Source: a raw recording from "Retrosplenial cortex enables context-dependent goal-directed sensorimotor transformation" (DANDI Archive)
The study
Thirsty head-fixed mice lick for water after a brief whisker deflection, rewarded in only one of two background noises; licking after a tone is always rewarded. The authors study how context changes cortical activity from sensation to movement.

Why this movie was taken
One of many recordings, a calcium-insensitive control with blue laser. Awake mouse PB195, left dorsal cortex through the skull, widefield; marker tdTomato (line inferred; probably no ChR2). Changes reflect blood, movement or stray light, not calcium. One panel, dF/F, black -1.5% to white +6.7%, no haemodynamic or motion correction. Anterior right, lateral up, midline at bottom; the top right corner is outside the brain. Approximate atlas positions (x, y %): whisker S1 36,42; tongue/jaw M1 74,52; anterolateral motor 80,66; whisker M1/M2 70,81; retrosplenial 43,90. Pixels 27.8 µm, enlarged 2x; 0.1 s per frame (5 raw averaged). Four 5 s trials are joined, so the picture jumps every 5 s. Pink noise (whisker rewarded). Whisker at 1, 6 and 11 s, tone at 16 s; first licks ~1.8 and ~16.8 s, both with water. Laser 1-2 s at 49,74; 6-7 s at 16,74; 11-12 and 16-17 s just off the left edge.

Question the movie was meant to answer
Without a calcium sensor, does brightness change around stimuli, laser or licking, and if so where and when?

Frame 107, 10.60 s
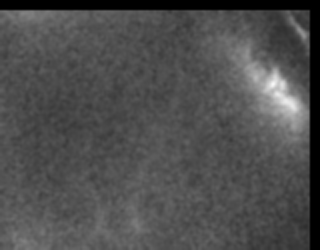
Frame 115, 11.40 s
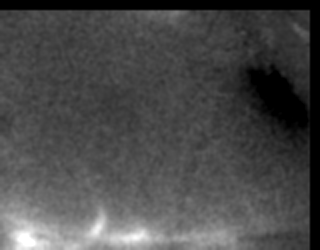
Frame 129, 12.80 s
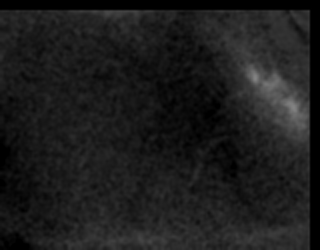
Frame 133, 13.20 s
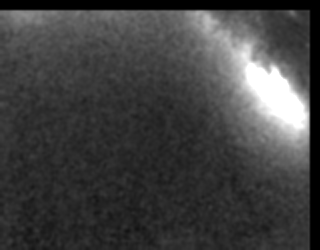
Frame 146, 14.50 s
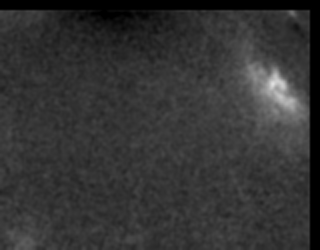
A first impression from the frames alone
Midline veins brighten before the margin falls and stay bright after it recovers. Seen: at 11.3 s (frame 114) the midline is strongly bright while the margin is near baseline. At 17.0 s (frame 171) the midline veins and lateral edge are bright although the anterolateral dark zone has gone. In trial 2 the midline brightens steadily from 6.2 s while the margin briefly rebounds. Established: less haemoglobin in a vein lets more fluorescence through. Inference: body bracing may raise venous pressure or deform the brain and empty the midline veins, partly independently of the displacement seen at the margin. A speculative extension is that blood is exchanged between the midline sinus and veins or sinuses near the anterolateral margin. If so, this 'motion artefact' contains a real vascular event too fast for arteriole dilation.

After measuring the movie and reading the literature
Midline brain veins brighten when mice react
In three mice whose fluorescent marker cannot report nerve activity, the midline of the brain and the veins there brightened after all 12 whisker touches or tones examined, usually at the same moment as the front-side brain edge darkened rather than before it; this fits blood leaving the veins during a movement, but a shift of the brain has not been excluded.

First, what is missing or went against the finding. The mean fluorescence image, blood-sensitive reflectance, vein diameter and body video were not available, so cause is untested. The claim that the midline brightens before the margin falls does not hold: over 12 events the median difference is 0.00 s, or -0.01 s with unclipped pixels. Three of four main trials do show a lead in the second analysis, clearest in trial 3, but none of the eight events from other movies shows one.

What is seen is a robust paired change. The marker, tdTomato, is blind to calcium. After the cue the midline brightens by 4.2-6.0 % and the anterolateral margin darkens by 4.5-5.9 % in 4 of 4 main trials, with the rise clear by the 1.1 s frame. The pair recurs in 8 of 8 whisker or tone trials that met the event criterion in three other movies, and in episodes of a no-laser movie; 0 of 4 no-stimulus laser trials met the criterion. The laser alone is therefore not the cause. No registered lick is needed in main trials 2 and 3.

The midline tends to outlast the margin: 11 of 12 events with unclipped pixels, and 10-11 of 11-12 with pixels selected from other trials. The full margin area gives the reverse in 10 of 12, but it is 25-55 % clipped. In the no-laser movie the two regions sometimes change separately.

Is it blood or displacement? Veins in mouse PB195 brighten as narrow one-signed ridges without dark flanks, which argues against sideways shift and favours less haemoglobin. Against this, a neighbouring vessel shows a two-signed displacement pattern in step with both regions, and displacement proxies plus margin predict 77 % of the midline in the main movie and 47 % in another movie of the same mouse. In the other two mice the ridges are weak. I give a venous component mixed with motion about 50 %, motion alone about 45 %. Blood exchange with the margin has no support.

The source paper reports no such dynamics in its tdTomato and GFP controls, and the parts I read do not discuss these veins; its figures were unavailable. The nearest paper opened, PMC11931294, already reports an early haemoglobin fall in these draining veins at locomotion onset. What remains new is the cue-locked, 0.1-0.2 s onset in an inert-marker control over the retrosplenial coordinate. It is a caution for uncorrected imaging there after about 0.1 s, and does not address the paper's 60 ms result.

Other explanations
1. Pure displacement, tilt or defocus (about 0.45). FOR: the two-signed vessel shift, the 77-94 % prediction in main, and one-signed zones at opposite edges of the field; movement along a vein that darkens toward the sinus also looks one-signed. AGAINST: narrow one-signed vein ridges without dark flanks; only 47-51 % prediction in 280; size of change against 27.8 µm pixels (inference, uncalibrated). Prediction by proxies does not decide it, since one movement would drive both blood and shift.
2. Blood exchange between sinus and margin (under 0.03). FOR: opposite signs. AGAINST: margin is a diffuse zone without vein shape; margin-dark stretches without midline brightening in 275.
3. Laser light (under 0.02). AGAINST: 0 of 4 no-stimulus laser trials; present without laser in 275.
4. Slow hyperaemia (under 0.03). AGAINST: wrong sign and onset in 0.1-0.2 s.
5. For the 'before' part: clipping plus global brightening hiding the margin fall, in one or two trials (about 0.75). The unclipped, parenchyma-corrected +0.09 to +0.51 s in three of four main trials speaks against this rival; the 12-event medians speak for it.

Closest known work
NEAREST, PMC11931294 (Eyre et al. 2025; opened): locomotion onset in awake head-fixed mice causes a fast early haemoglobin fall in large veins draining to the sagittal sinus (mean minimum -2.77 %) and in meningeal veins (-3.97 %), before the cortical rise; the authors raise intracranial-pressure compression and space-saving. Same: structure, implied sign, early. Different: locomotion rather than whisker/tone cue, reflectance rather than inert fluorophore, no comparison with a brain-edge signal in the passages read. Left as new: only the cue-locked 0.1-0.2 s onset in an inert-marker widefield control.
PMC12119086 (opened): inert GFP brightens about 1 % at locomotion onset, attributed to vasoconstriction; sagittal sinus suspected in ACC; licking and chewing move the brain. Different: no draining-vein map in the passages read.
PMC4181491 (search abstract only, not opened): most dural vessels constrict during locomotion.
Abdominal-muscle-driven brain motion: recalled from memory, not found by my searches.

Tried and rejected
Midline leads as a rule: rejected (12-event median 0.00 and -0.01 s). Midline and margin as one signal: rejected (margin alone 54 % in-sample; stretches apart in 275). Laser alone: rejected (0 of 4). Lick required: rejected for a registered lick in main trials 2-3. Persistence as an effect of choosing early-dropping pixels: rejected (late and long windows agree). Full margin ROI for persistence: not trusted because clipped, though it gives the opposite answer. Frame-difference cross-correlation: weak (-0.34 at 0.1-0.2 s margin delay in main, -0.5 at zero in 366). Registration: impossible without mean image.
COULD PROCESSING PRODUCE IT? Averaging to 0.1 s and clipping can produce or hide leads under 0.1 s and change recovery order. Percentile baseline subtraction sets what looks 'near baseline' (frame 114) but not the changes. Joining trials cannot explain changes 1 s after each join. The 2D view through skull mixes dura, sinus and cortex. Short excerpts limit the count to 12 events.

